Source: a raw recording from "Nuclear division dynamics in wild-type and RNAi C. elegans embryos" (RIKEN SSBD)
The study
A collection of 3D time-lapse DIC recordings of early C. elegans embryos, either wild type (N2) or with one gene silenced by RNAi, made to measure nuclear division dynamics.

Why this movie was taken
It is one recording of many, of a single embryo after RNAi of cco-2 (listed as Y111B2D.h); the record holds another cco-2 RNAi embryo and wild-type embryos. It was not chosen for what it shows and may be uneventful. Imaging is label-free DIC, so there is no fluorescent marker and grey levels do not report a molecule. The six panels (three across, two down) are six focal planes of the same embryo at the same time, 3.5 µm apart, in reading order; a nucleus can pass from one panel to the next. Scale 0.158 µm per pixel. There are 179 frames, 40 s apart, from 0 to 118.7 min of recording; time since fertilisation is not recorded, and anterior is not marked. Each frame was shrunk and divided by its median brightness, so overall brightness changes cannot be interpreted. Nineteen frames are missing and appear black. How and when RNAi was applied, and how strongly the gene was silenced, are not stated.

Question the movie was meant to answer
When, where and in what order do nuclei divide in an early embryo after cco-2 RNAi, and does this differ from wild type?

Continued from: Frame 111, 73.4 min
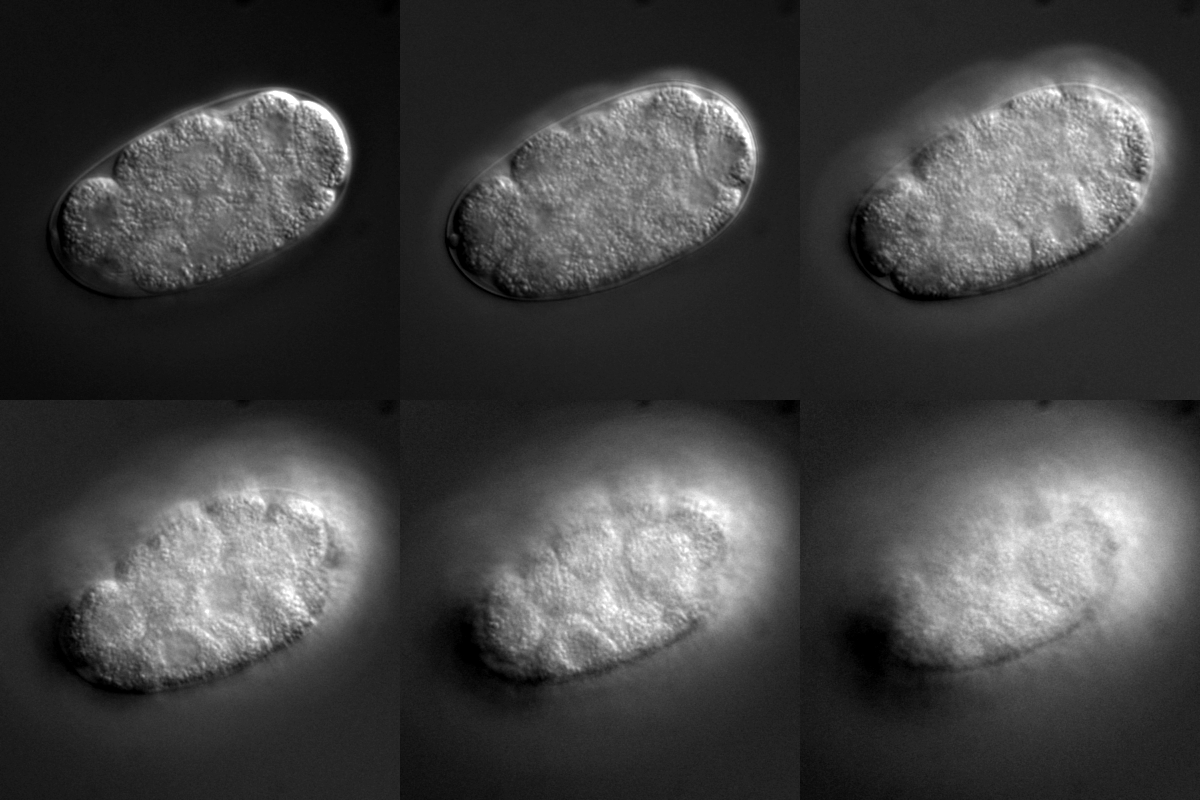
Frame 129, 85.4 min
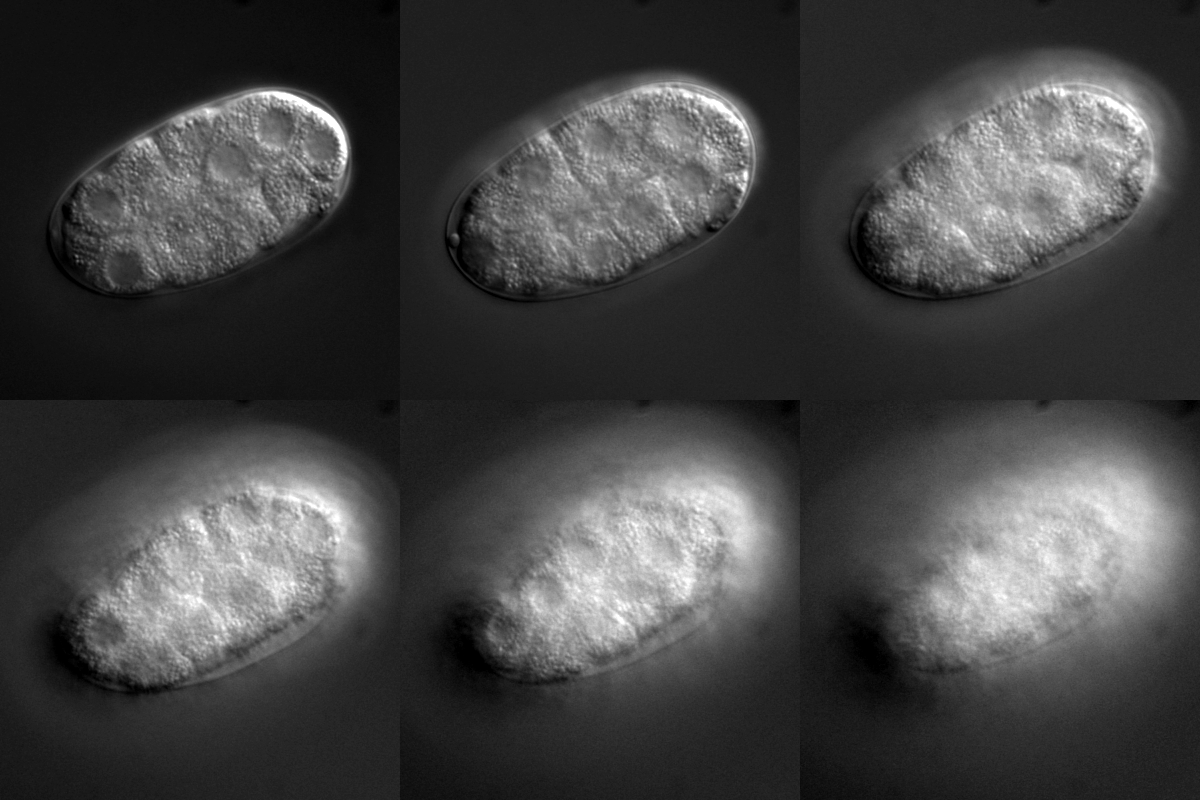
The AB lineage has passed through its mitotic round and returned to interphase, probably taking AB from about 8 to 16 cells, and the germline precursor P3 has divided behind it. At 73.4 min the anterior cells are rounded without clear nuclei. A smooth clear area, probably a re-forming nucleus, appears at the anterior end by about 74 to 75 min, and the deep dorsal cleft and scalloped outline relax by about 79.4 min. By 85.4 min several enlarged nuclei lie at different depths, including two side by side at the anterior end in the top plane. This supports cleavage after the mitotic rounding, although individual sisters cannot be paired.

P3's nucleus, near the posterior tip, is outlined at 73.4 min and fades by 74.7 min, leaving an elongated clear zone at 75.4 min. A notch then cuts the posterior end by 76.7 min, and by about 79 min a small ventral cell, probably P4, lies below a larger dorsal one, probably D. The germline thus again divides unequally and after AB.

The probable Ea nucleus stays intact but moves inward: it lies about 9 µm ventral of the embryo's long axis at 72.0 min, about 7 µm at 79 min and about 4 µm by 85.4 min. That fits the start of gastrulation, in which Ea and Ep leave the ventral surface [PMC3583717]; the driving forces are not visible. The continued cleavage shows no division block after cco-2 RNAi.

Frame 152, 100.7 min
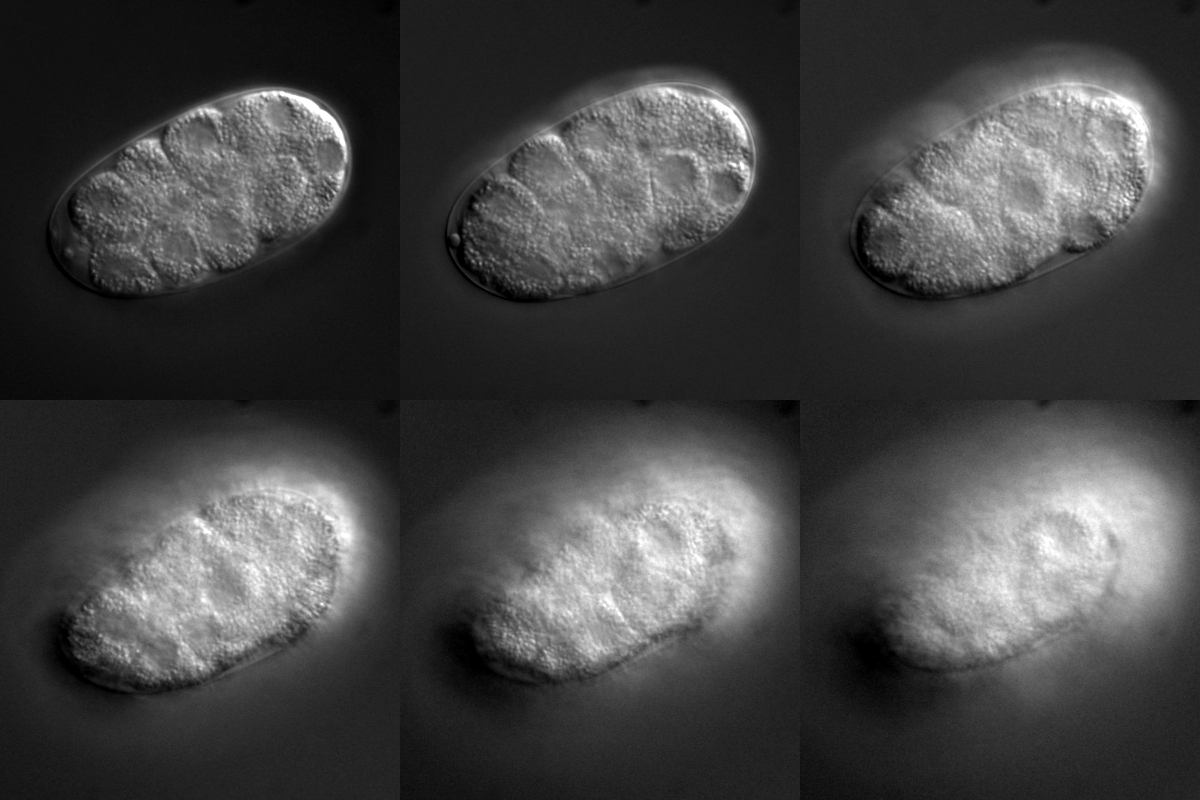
AB cells spend most of this interval in a long interphase and are only now entering the round that will divide 16 AB cells. Their anterior, dorsal and ventral nuclei stay sharp and large through about 98.7 min, then begin to blur by 99.4 to 100.7 min while the cells bulge apart, probably through mitotic cortical stiffening. Breakdown is thus starting about 27 minutes after the previous AB round, clearly longer than the 20 minutes before it.

Other lineages divide earlier. Posterior-dorsal top-plane nuclei fade between about 88 and 92 min as rounded cells open a deep notch there, then smaller nuclei appear by 96.0 min and the cells flatten together. These are probably C's daughters, about 24 minutes after C's own breakdown, beside D; sisters cannot be paired.

The probable Ea nucleus stays intact and completes its inward shift. From about 92 min it lies within roughly 2 µm of the embryo's long axis, having started near the ventral surface, while a ventral gap opens beneath the shell around 86 to 95 min. This fits gastrulation, which in wild type begins when Ea and Ep internalise [PMC3583717]; apical constriction itself is not resolved. The probable Ep nucleus, farther posterior in the second plane, is also intact. These long interphases fit the gap phase that E's daughters acquire in wild type [PMC4309120]. The probable P4 remains a small rounded cell at the posterior ventral surface.

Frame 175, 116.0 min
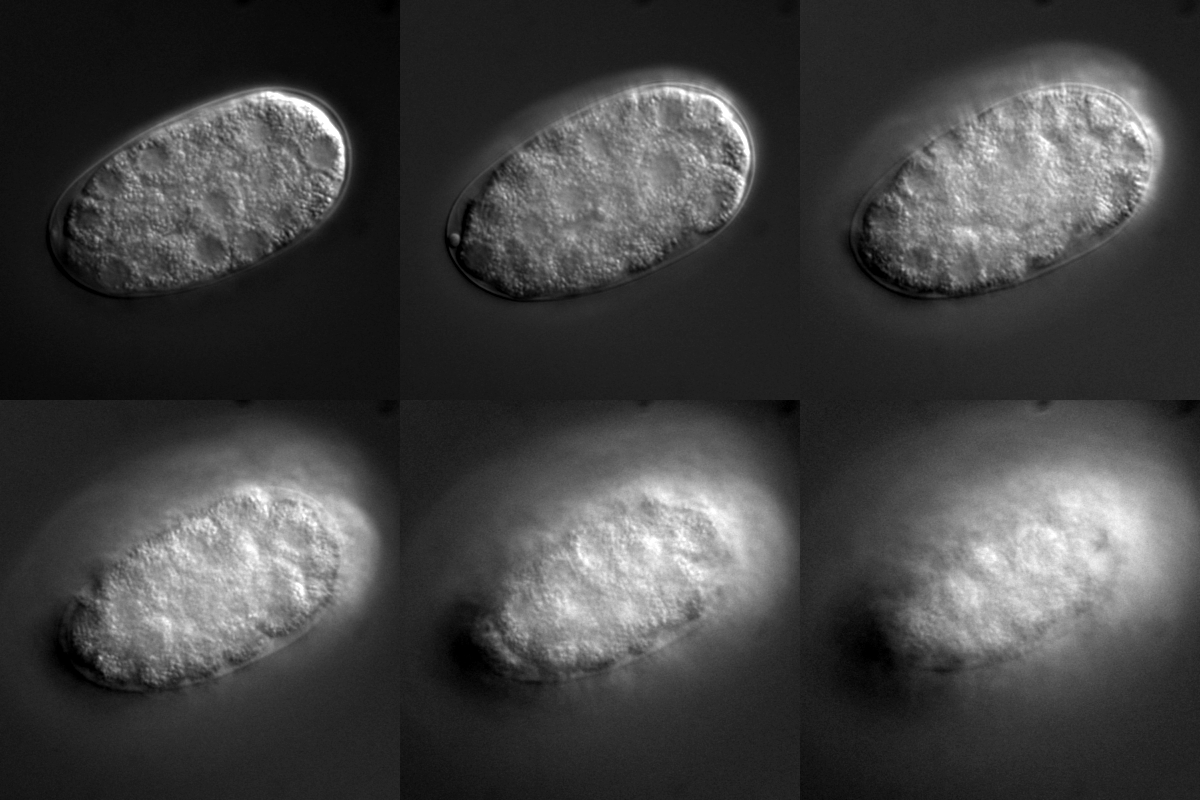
The AB lineage completes the division from 16 toward 32 cells and re-enters interphase, while the first gut precursor enters mitosis. AB nuclei are gone by about 102 min, and the anterior and dorsal cells are strongly scalloped from 102.7 to 106 min as they cleave. New, smaller nuclei appear from about 105 min and are distinct by 108 to 109 min, and the cells flatten together. By 116.0 min many such nuclei lie near the surface, consistent with AB having reached about 32 cells, though an exact count is not possible.

The central nucleus, probably Ea's, is sharp in the second and third planes at 108.0 min, blurs from 108.7 min and is lost by 110.7 min, suggesting envelope breakdown about 50 minutes after E's. In wild type these cells also cycle slowly, because they acquire a gap phase [PMC4309120]. A second large nucleus, farther posterior in the second plane and probably Ep's, has been present alongside it throughout and is still intact at 116.0 min, so it is not the central nucleus shifted in depth.

A ventral notch toward the posterior is prominent in the deeper planes around 110.7 min, then shallows. It lies near where the gut precursors went inside and could reflect neighbours closing over them, or neighbours rounding in mitosis; the two are not separable here. Cleavage continues after cco-2 RNAi.

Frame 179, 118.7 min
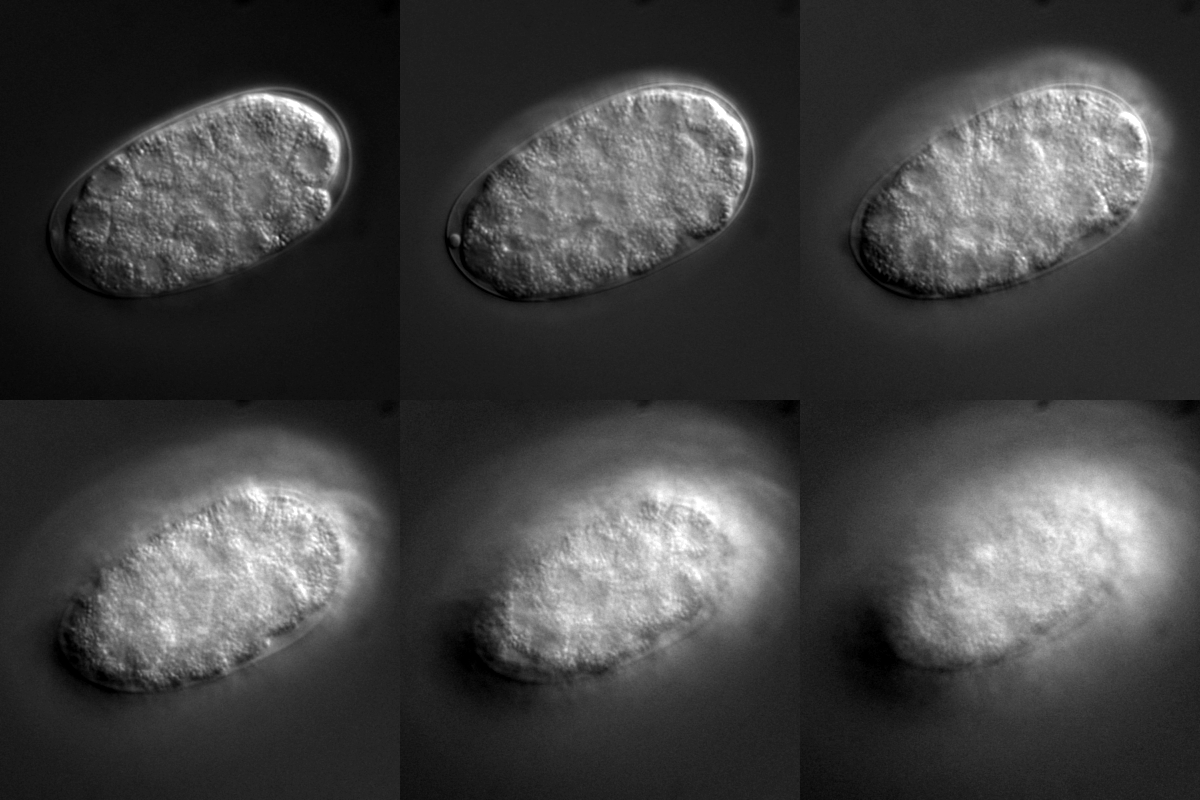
The second gut precursor is probably entering mitosis as the recording ends. The large posterior nucleus in the second plane, probably Ep's, is round and sharp at 116.7 min, fades by 117.4 min and cannot be found from 118.0 min, suggesting envelope breakdown. That is about 7 minutes after the more central nucleus, probably Ea's, was lost; whether this spread between sisters is unusual needs comparison embryos.

Several small surface nuclei that were clear in the top plane at 116.0 min are blurred or lost by 118.7 min, mainly on the ventral side, while anterior and posterior ones remain. Only about 17 minutes have passed since the last AB breakdowns, much less than the preceding AB cycle, so a new general AB round is unlikely; these may be other descendants, such as MS's, or nuclei moving in depth.

A small cell at the posterior ventral end rounds up behind a cleft, and posterior ventral cells pull back from the shell, probably through mitotic stiffening; continuing gastrulation could contribute. No cleavage from these entries is established.

Early division order therefore resembles wild type after cco-2 RNAi. Whether the rounds are slowed needs more embryos at a known temperature.

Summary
The early embryo alternates DNA replication and mitosis within a fixed volume, and polarity gives its daughters different sizes and cycle lengths. Here the joined pronuclei centred and lost their envelopes between 2.0 and 3.3 min. The zygote cleaved into a larger AB and smaller P1 by 8.7 min. AB lost its nucleus by 19.3 min and P1 about two minutes later, giving four cells by 24.7 min. Envelopes then broke down in ABa and ABp (about 35–36 min), EMS (about 39 min) and P2 (42.7–44.7 min), producing the eight-cell arrangement around 46 min. AB granddaughters entered mitosis at 52–53 min, MS and E at about 60–61 min, C at about 66–67 min, the next AB round at 72–73 min and P3 at about 74–75 min. The 16 AB cells entered mitosis late, at about 99–102 min, after C's probable daughters (about 88–92 min). The probable Ea nucleus moved from about 9 µm ventral of the long axis at 72 min to within about 2 µm by 92 min, consistent with gastrulation, and was lost near 110 min; the probable Ep nucleus was lost near 117 min. Cells repeatedly rounded, withdrew from neighbours or the shell, then flattened together, probably as mitotic cortical tension rose and fell.

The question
Partly answered. Nuclei divided in the order zygote, AB, P1, ABa and ABp, EMS, P2 (3.3–46.0 min), then AB granddaughters, MS and E, C, the next AB round and P3 (52–79 min). The AB daughters divided almost together, so their relative order is uncertain, as is that of MS and E. Names after the eight-cell stage are probable, and individual AB cells cannot be paired after about 64 min. This order, with unequal P1, P2 and P3 cleavages, resembles wild type. On timing, a wild-type embryo from the same collection (wt_N2_030228_02), whose zygote nucleus broke down at nearly the same recording time, lost AB-lineage nuclei at about 16, 31, 46, 63 and 88 min, against 19, 35, 52, 73 and 101 min here. The other cco-2 RNAi embryo was intermediate for the first four rounds (about 17, 33, 49 and 67 min). This suggests a modest slowing, about 14% from AB to the 16-cell AB round in this pair, but temperature, knockdown strength and normal variation are unknown, so it is not established. Missing frames and 40 s sampling also blur exact times.

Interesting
1. AB-lineage envelope breakdowns were spaced about 16, 17, 20 and 28 min apart. Wild-type cycles also lengthen as cell volume falls [PMC4309120], and the wild-type recording shows the same trend (about 15, 15, 17 and 25 min), so the lengthening itself is not evidence of an energy deficit; the extra minutes in each round might be. I am fairly sure of the trend, less of its cause. Nuclear tracking in several temperature-matched embryos, with measured cco-2 expression, oxygen consumption and ATP, would separate these.

2. ABa and ABp divided through depth, and their daughters skewed at 36.7–38.0 min. Chiral cortical flow probably acted, implying that left-right patterning survived this RNAi. The skew is fairly clear; its handedness depends on image orientation. Tracking spindles and labelled NMY-2 in several embryos, with the optical orientation calibrated, would test it.

3. The probable Ea nucleus moved about 7–8 µm inward between 72 and 92 min without dividing, so gut-precursor internalisation seems to proceed after this RNAi. I am fairly confident of the movement, less of the cell's name. Its nucleus was lost about 7 min before the presumed Ep's. Lineage tracking with a gut marker and labelled membrane and myosin would test identity, apical constriction and whether that spread is normal.

4. Transient shell gaps and clefts accompanied several divisions, strikingly around 36, 46 and 73 min. Mitotic cortical tension may help repack cells; I am moderately confident of the timing, but not the mechanism. Labelled membrane, chromatin and myosin, cortical laser cuts and acute myosin inhibition would test it.

